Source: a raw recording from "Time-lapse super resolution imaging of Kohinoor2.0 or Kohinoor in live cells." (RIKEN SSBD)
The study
The authors image live cells expressing the photoswitchable green fluorescent protein Kohinoor or its engineered variant Kohinoor2.0 by SPoD-OnSPAN, which reconstructs super-resolved images from polarization-modulated exposures at about 1 W/cm2.

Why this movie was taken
It is one of eight short actin series comparing the two proteins, four cells each, chosen for similar mCherry expression. This cell has the original Kohinoor, the reference. It is a live COS7 cell (African green monkey kidney line) expressing mCherry-P2A-LifeAct-Kohinoor; no drug or stimulus is recorded. Greyscale is reconstructed LifeAct-Kohinoor on actin filaments; mCherry is not shown. Each image was computed from 18 exposures taken in 6 s. The cell was imaged every 3 min, but only selected points were kept. Six frames are shown, nominally 1 h apart; times are uncertain (0 to 5 h by the listed interval, but the protocol lasted 4 h) and steps may be uneven. Single filaments cannot be reliably followed across these gaps. Field 10.2 µm (0.02 µm per pixel), part of a cell. Contrast is fixed (gamma 0.55), without bleach or drift correction, so brightness may reflect bleaching, focus or actin. A faint fixed ring near the top is probably an optical artefact.

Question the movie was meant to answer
How do the labelled actin network and its signal compare between time points during hours of repeated super-resolution imaging with Kohinoor?

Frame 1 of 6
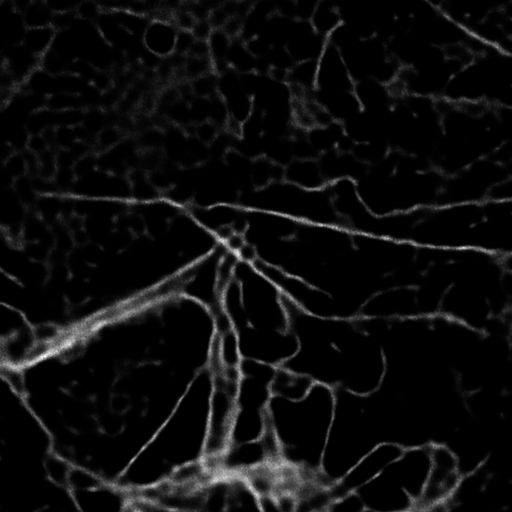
This COS7 cell's actin cytoskeleton is a set of filaments that constantly polymerise, disassemble and are rearranged by crosslinkers and myosin II. LifeAct-Kohinoor reports it by binding filaments weakly and reversibly; in other cells LifeAct exchanges within seconds, so each image samples the network of the moment, and bleached probe can be replaced while an unbleached pool lasts. Each repeated exposure series switches and excites Kohinoor, so the experiment tests whether signal and network both survive hours of imaging.

At the start the network is well labelled and has several architectures. Bundles converge on a junction near the centre, and the thickest, splitting into parallel strands, runs from there toward a second junction. Long, straight strands are probably under myosin tension, whereas curved, hooked ones look slack. Paired struts link the central junction to a dense actin patch below, where filaments are too crowded to separate. Above lies a fainter polygonal mesh, probably cortical actin, although reconstruction can sharpen weak signal into net-like texture. The dark gaps hold little detectable filament in this focal plane, not necessarily none. Neither myosin nor adhesions are labelled, so tension and anchorage remain inferences, and one frame cannot show turnover.

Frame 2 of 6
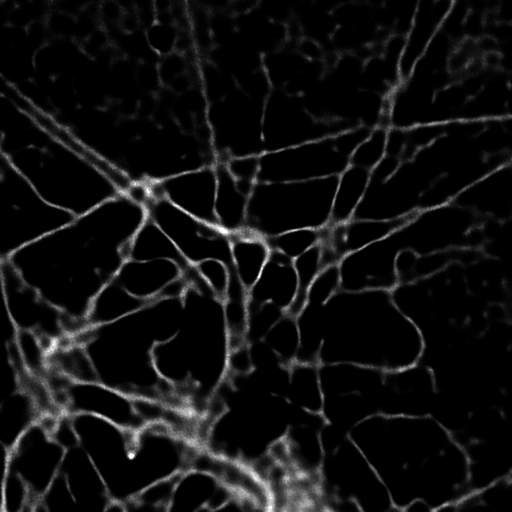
The cell has rebuilt and enlarged this part of its actin network over roughly an hour. Labelled strands add up to about 30% more length, the whole-field LifeAct-Kohinoor signal is nearly half as high again, and the strongest bundles are about a fifth brighter, so new assembly, or actin entering this field and focal plane, has outweighed any bleaching. The thick bundle that ran from the central junction to one side is no longer recognisable as one unit. In its place, thinner bundles meet at several junctions, joined by struts and closed loops. Turnover probably frees actin for new filaments while crosslinkers and myosin II gather existing ones into foci. Myosin need not lead, however: in HeLa cortex, star-like actin patterns depend mainly on Arp2/3 and persist without myosin activity (PMC5316839). Bundles bend where side strands join, as expected if tension is shared across junctions, while the hooked, free-ended strands look slack. Cell movement or uncorrected drift could also contribute.

The dense patch below persists in altered form. The faint upper mesh has thinned on one side, while distinct bundles now cross the upper region. Since bundles brightened, uniform bleaching does not explain that loss; cortical remodelling or a focus shift could. The network therefore remains organised and detectable, but this does not show that imaging leaves its dynamics unaffected.

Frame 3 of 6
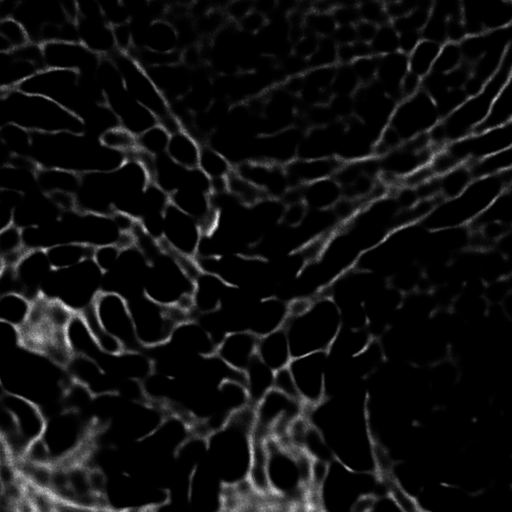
The cell has replaced its network of converging bundles with a more divided one. The central junctions of the last frame and the long bundles that met there are no longer recognisable, and the central area has lost about half its signal. Toward one side, roughly parallel strands now run together, cross-linked by short struts, and are probably still under tension. Elsewhere actin forms small closed cells, wavy strands, free ends and hairpin loops beside a newly compact dense patch. Such bends would fit bundles that lost an anchor or were buckled by myosin II, with severing and disassembly removing others, but the gap hides the order of events, and cell movement could have brought different actin into view.

The upper region gains actin, but mainly as distinct branched strands; the faint mesh between them has changed little and has not refilled the side that thinned earlier. This looks more like bundle or cortical strand assembly there than recovery of the original fine mesh, though a focus change could contribute.

LifeAct-Kohinoor still resolves thin strands, but the strongest bundles are about a quarter dimmer than in the last frame, back near their starting brightness, perhaps because they hold fewer filaments or because some probe has bleached. Without an unimaged control, light stress cannot be separated from ordinary turnover.

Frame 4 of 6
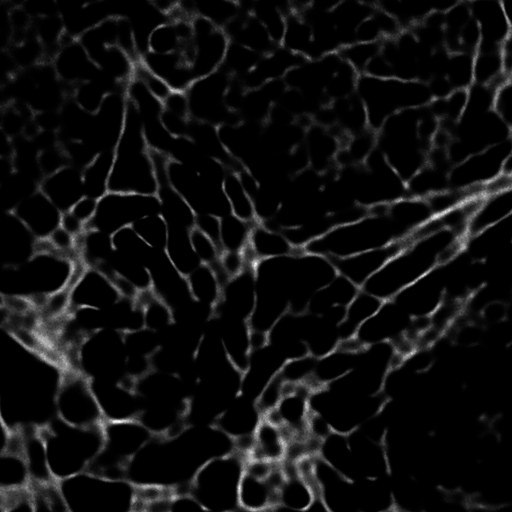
The cell has gathered part of its actin into fewer, more convergent bundles while keeping the broad layout of the network. The roughly parallel strands on one side of the field now merge toward the edge into a thick bundle and fan out inward to several junctions. Crosslinkers and myosin II probably zipped neighbouring strands together, although new assembly in the same zone would look similar. Its similar orientation suggests a persistent line of tension even as individual strands are replaced. Below it, thinner strands and a frayed actin strip have appeared with much the same orientation.

The hairpin loops are gone, but the compact patch beside them has stayed in place and broadened, now with a straight, taut-looking edge. Between it and the central strands, actin is reduced to faint fragments and free ends, as expected if disassembly outpaced assembly there. The dense lower patch now resolves into small closed cells, through loosening or a focus change. Coarse branched strands are also more prominent in the upper region, so assembly or regrouping was not confined to the merging bundle.

Total signal is essentially unchanged, the merged bundle is bright and thin strands remain resolvable, so over this interval frame 3's dimming has not continued.

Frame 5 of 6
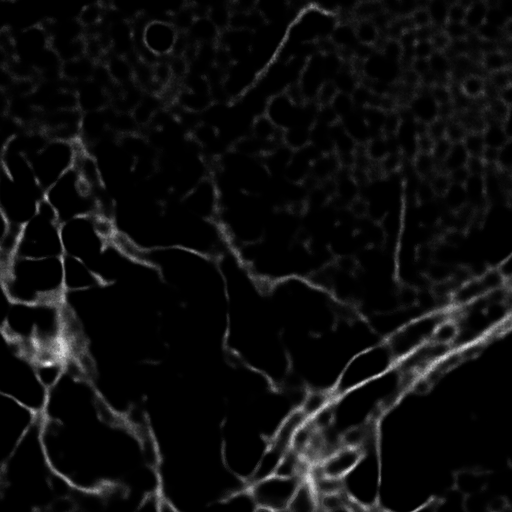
The cell has concentrated its actin into two bundle systems and lost most of the network between them, where signal falls by about two thirds. The convergent bundles still run in much the same direction, which supports a persistent line of tension. The main ones now lie some 2-3 µm lower and continue as long, smooth strands into the dense lower patch. That patch and the actin-rich one on the opposite side stay roughly in place, so uniform drift is an unlikely explanation. Part of the new system lies along the thinner strands and frayed strip that already ran there in the last frame, so thickening of those strands while the upper bundles disassembled fits at least as well as lateral sliding.

The central junctions and their cross-links have given way to a few thin, wavy, apparently slack strands, probably because disassembly and myosin-driven gathering outpaced assembly there.

Above, most distinct branches have been replaced by a faint honeycomb with openings about 0.35 µm apart. Some of it may be cortical actin, but part of its pattern falls in the same positions as faint texture in frames 1, 2 and 4, which a cortex that keeps turning over should not preserve. A fixed imaging pattern and reconstruction of weak, diffuse probe therefore contribute. Bundles remain bright, so uniform bleaching alone cannot explain the regional losses.

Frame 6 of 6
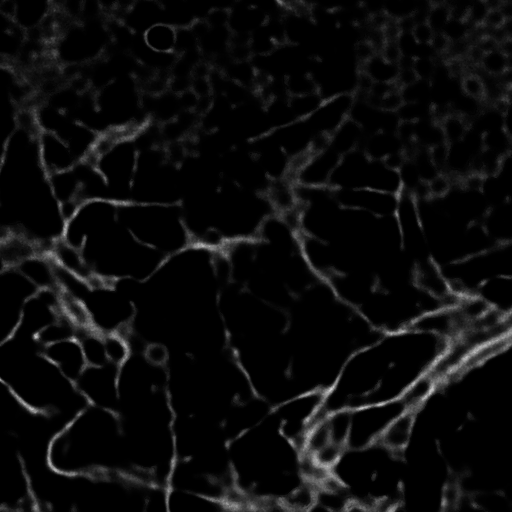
The cell has re-formed branches and junctions in the central area it had thinned out, so that loss was partly reversible: central signal recovers to about half its level in frame 4. A new hub has appeared above, and a diagonal strand now runs from it to the convergent bundles. It is straighter than the wavy strand previously near that position, as if loaded again, although a replacement filament would look the same. Assembly and crosslinking have probably overtaken disassembly here.

Elsewhere the balance runs the other way. The compact patch on the opposite side has opened into an elongated bundle with closed loops and hooked ends and lost about 70% of its signal, probably by dispersal or partial disassembly. The lower patch stays roughly in place but loses more than a third. The thick convergent bundle and a few thin strands also persist, so somewhat more of the layout carries over than before. Either remodelling slowed or this interval was shorter.

The honeycomb is patchier, from thinning cortical actin, weaker probe or focus. Kohinoor still resolves thin strands and bright bundles, but total signal is now the lowest of the series, about a fifth below the start and nearly half below frame 2, and the strongest bundles are dimmer too. Bleaching has not erased the signal, but probe loss, actin loss and focus cannot be separated. Continued remodelling argues against a frozen network, but does not exclude subtler light stress.

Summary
This COS7 cell continually rebuilds its actin network. Assembly and disassembly replace filaments, while crosslinkers and myosin II, both unlabelled here, probably gather them into bundles and junctions; Arp2/3-driven assembly could also form such junctions. LifeAct-Kohinoor binds reversibly, so each image samples the actin present at that moment.

At nominal 0 h, thick bundles met at a central junction linked to a dense lower patch. By about 1 h a larger, brighter network of thinner bundles joined several junctions, and by about 2 h this had given way to roughly parallel strands, small closed cells and hairpin loops. At about 3 h strands on one side merged into a convergent bundle. By about 4 h the main bundles lay lower, partly where thinner strands already ran, and most of the central network had gone. At about 5 h, or 4 h if the protocol length is right, branches and a new hub had partly refilled it. The lower patch persisted throughout, though its structure changed and it dimmed at the end; a second patch on one side held from frame 3 to frame 5, then opened up. Local rebuilding thus occurred within a partly stable layout.

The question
The movie answers this partly. The network clearly differs between time points: frames 1 and 2 share few recognisable bundles, central actin thins by frame 5 and partly returns by frame 6, and the convergent bundle carries over from frame 5 to frame 6. The signal lasts but is not constant. It peaks in frame 2, levels off in frames 3 and 4, and is lowest in frame 6, about a fifth below the start and nearly half below the peak. Uniform bleaching cannot explain the early rise or regional losses that partly reverse, but net probe loss is plausible late on; focus and actin amount also affect brightness. This cell is a favourable case: in the three other original-Kohinoor cells, whole-field signal fell by about 55%, 87% and 89% over their series. One Kohinoor2.0 cell that was compared fell by about a third. Changing fields of actin and no unimaged control mean that light stress cannot be excluded, nor the two proteins ranked, from this movie.

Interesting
1. The convergent bundles keep a similar orientation in frames 4 to 6 while their position and branches change. A lasting anchor or line of tension could guide successive bundles. I am moderately sure of the orientation, but not of the cause. Imaging paxillin and myosin II at 3 min intervals, then cutting a bundle by laser to measure recoil, would test it.

2. The dense lower patch outlasts the surrounding bundles, opening into closed cells in frame 4 and losing over a third of its signal only in frame 6. It could be a site of sustained nucleation or an adhesion-linked anchor. I am fairly sure it persists, but its identity is a guess. Photobleaching recovery, adhesion markers, and Arp2/3 or formin inhibitors could distinguish these.

3. In frames 5 and 6 a faint honeycomb, with openings about 0.35 µm apart, borders the bundle region. It could include thin cortex excluded from contractile zones. My confidence in that is low: part of its pattern stays at the same positions between frames 1 and 6, so some is a fixed imaging pattern, and typical cortical mesh sizes are put at only 10-15 nm (PMC5390943), far finer than these openings. Phalloidin imaging by another super-resolution method, a cell-free blank, and reconstruction of simulated diffuse signal would test it.

